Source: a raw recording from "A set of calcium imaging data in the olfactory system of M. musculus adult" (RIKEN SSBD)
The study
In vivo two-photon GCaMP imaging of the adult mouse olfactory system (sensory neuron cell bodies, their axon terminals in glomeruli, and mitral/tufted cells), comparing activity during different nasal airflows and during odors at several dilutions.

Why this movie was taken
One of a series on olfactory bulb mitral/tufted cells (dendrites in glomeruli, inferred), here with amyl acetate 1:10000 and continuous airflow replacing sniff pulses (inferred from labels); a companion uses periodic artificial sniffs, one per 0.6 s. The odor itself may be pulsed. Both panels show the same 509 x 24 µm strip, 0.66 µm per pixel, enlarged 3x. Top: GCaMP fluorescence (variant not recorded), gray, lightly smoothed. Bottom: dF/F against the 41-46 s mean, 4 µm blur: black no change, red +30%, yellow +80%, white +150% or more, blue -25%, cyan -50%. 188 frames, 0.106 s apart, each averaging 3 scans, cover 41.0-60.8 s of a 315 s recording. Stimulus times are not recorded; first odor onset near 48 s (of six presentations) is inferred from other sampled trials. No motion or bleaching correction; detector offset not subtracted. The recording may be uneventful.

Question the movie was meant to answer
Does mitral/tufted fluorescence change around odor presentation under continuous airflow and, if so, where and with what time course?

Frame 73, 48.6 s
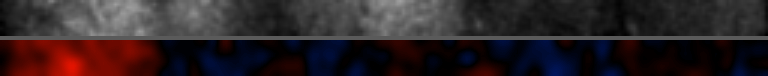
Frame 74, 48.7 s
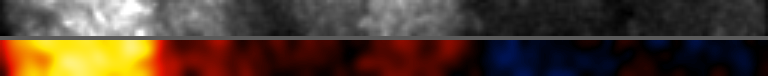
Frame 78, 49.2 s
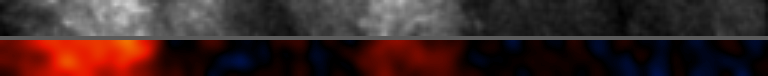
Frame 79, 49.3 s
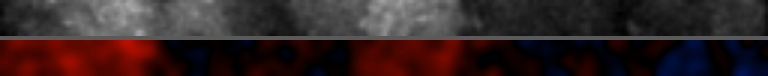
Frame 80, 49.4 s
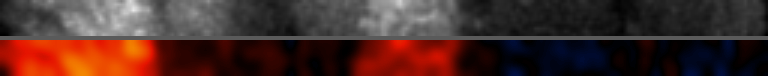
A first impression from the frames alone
A small focus leads the first burst and stays hottest in both bursts. At 48.6 s, one frame before the steep rise, the weak outer-lobe signal already peaks in one small spot at the dim/bright border. The same spot is still among the strongest points at 48.7, 49.2, 49.4, 49.5, 49.7 and 49.8 s, and a second focus near the inner border is strong at 49.4, 49.5 and 49.7 s. The notes treat the territory as rising almost uniformly. A repeated map within it suggests that some tufts or somata, or a subcompartment with denser sensory input, are recruited earlier or more strongly and may ignite the all-or-none burst. Unsubtracted detector offset lowers dF/F in dim tissue, so it would not create a hot spot there. Noise in one leading frame, or a partly cropped structure at the strip edge, remains possible.

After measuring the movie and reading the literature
Fixed bright spots in glomerulus; early start unrepeated
Two small spots in one odor-responding patch of mouse olfactory bulb brighten more than their surroundings in both bursts and, less clearly for one of them, in a second recording of the same tissue, but the apparent head start of one spot appears at only one of three response onsets, so it is not shown to trigger the burst.

The ignition claim fails its main test: the border spot A leads at 1 of 3 onsets available, and the inner spot B at none. The tests that would settle it, unaveraged scans of all six presentations and a cell marker, cannot be run on these files.

The bright patch at the left of the strip, probably the mitral/tufted dendrites of one glomerulus (inferred), fires two bursts about 0.6 s apart. Within it, the two spots are real as places of greater response. The normalized maps of burst 1 and burst 2 correlate at 0.957, and those of the main movie and a second recording of the same tissue at 0.887; among 1213 shifted or flipped maps of equal smoothness none exceeded 0.65. B is among the top 15% of blocks in 11 of 12 and 10 of 10 frames; A in 12 of 12 but only 5 of 10 in the companion. B is strongest in absolute change; A is ordinary there and stands out only relative to its dimmer baseline. Denser active dendrites, more indicator or less out-of-focus background could each do this; the cause is untested.

The head start rests on one averaged frame, chosen afterwards. In frame 73 A is 1.85 times the lobe mean against a usual 1.14, 3.2 to 4.4 noise units. It is unusual: searching the lobe, 0-1 of 60 baseline and 1-5 of 93 late frames have an equal or larger excess. Yet A shows none at burst 2 or in the companion. An injected lead of the same size is detected in 45 of 60 synthetic frames and would have shown at the companion onset (z 3.4), but not reliably at burst 2 (z 1.8), so the latter is a weak negative.

Could data handling make it? Three scans are averaged per frame, so real latency is blurred. Lower rows run ahead on rises and behind on falls, as line scanning would give, which favours low-lying A without removing its excess. In-plane motion is too small; axial motion is untested. The 4 um blur sets the apparent spot size. Nor does the burst look all-or-none: the companion's second peak is 0.87 against 2.17.

A trial-specific early event at A remains possible. The source paper was not found; the record is silent. The nearest opened work reports diverse time courses among sister tufted cells of one glomerulus (PMC6597857); others give onset spreads of several tens of milliseconds (PMC6397951) and occasional microdomains (PMC6265328). What remains is a stable amplitude map in one patch: modest, unsurprising.

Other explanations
1. A consistent early-recruited subcompartment or external tufted cell that ignites the burst: about 8%. For: frame 73. Against: 0 of 2 other onsets. The companion onset was sensitive enough to show an equal lead (expected z 3.4, seen -1.6); burst 2 was not (expected 1.8, seen -1.4). The response also looks graded: the companion's second peak is about 0.87 against 2.17 (gray scale partly clipped at the larger peak).

2. A real but trial-specific early event at A: about 45% as the cause of frame 73 alone. For: present in both panels; matched or exceeded anywhere in the lobe in 0-1/60 baseline and 1-5/93 late frames. Against: one averaged frame, picked after the fact, 1 of 3 onsets; comparable excesses do occur in late frames, and at burst 2 elsewhere in the lobe.

3. Noise plus raster timing plus an imperfect gain map as the cause of frame 73: about 45%. For: row asymmetry at all three onsets, A lies low in the strip, z depends on the gain map, and the main-gain map gives larger late-frame excesses in 5/93. Against: row correction lowers z only to 3.2-4.2.

4. Motion: about 3%. Measured in-plane shifts are too small; axial motion is not tested.

5. Offset or baseline division: does not create the lead, but contributes to A's apparent heat (A is ordinary in raw dF). Suppressed dF/F in the dimmer tissue can make a relative peak just inside the border look more focal. B is not explained this way.

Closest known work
Nearest: PMC6597857 (opened in passages): two-photon GCaMP, artificial inhalation, mouse mitral/tufted cells; sister superficial tufted cells of one glomerulus differ in time course. Same: output heterogeneity within a glomerulus. Differs: identified cells over many inhalations, not spots in neuropil. Left as new: only that an amplitude map in this patch is stable across two recordings, a small addition.

PMC6397951 (opened in passages): onset latencies of juxtaglomerular cells of one glomerulus fall within several tens of ms, against about 150 ms across glomeruli. Same: near-synchronous onset; a 45 ms lead is of the order of that spread. Differs: cell type and recording method.

PMC6265328 (opened in passages): microdomains within glomeruli from mixed sensory input, about 5% of glomeruli in normal or OMP+/- mice. Same: substructure inside a glomerulus. Differs: odor tuning of inputs; one odor here.

PMC6175855 (opened in passages): single-glomerulus neuropil signal; no onset focus seen in the passages.

PMC5890244 (abstract only): sister mitral/tufted cells are temporally diverse.

PMC6709216 (abstract only): external tufted cells excite mitral cells, the basis for the ignition idea; slice recordings.

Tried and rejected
Smoothing as the cause of matching maps (surrogate r at most 0.64). In-plane motion (shift <=0.15 px). Colour-map artefact (gray panel shows the same frame 73 excess). Saturation: frames 75 and companion 77 are white-clipped and were left out of gain maps and counts; frame 76 is partly clipped but was used. Static gain alone for frame 73 (residual z 3.2-4.4). B as a leading site (at burst 1 half-norm 123 vs 116 ms at the centre). One registration run failed on a software argument and was repeated in a check. The sensitivity test missing from the first version was run. Not possible: unaveraged scans, other presentations, axial motion, structural marker.

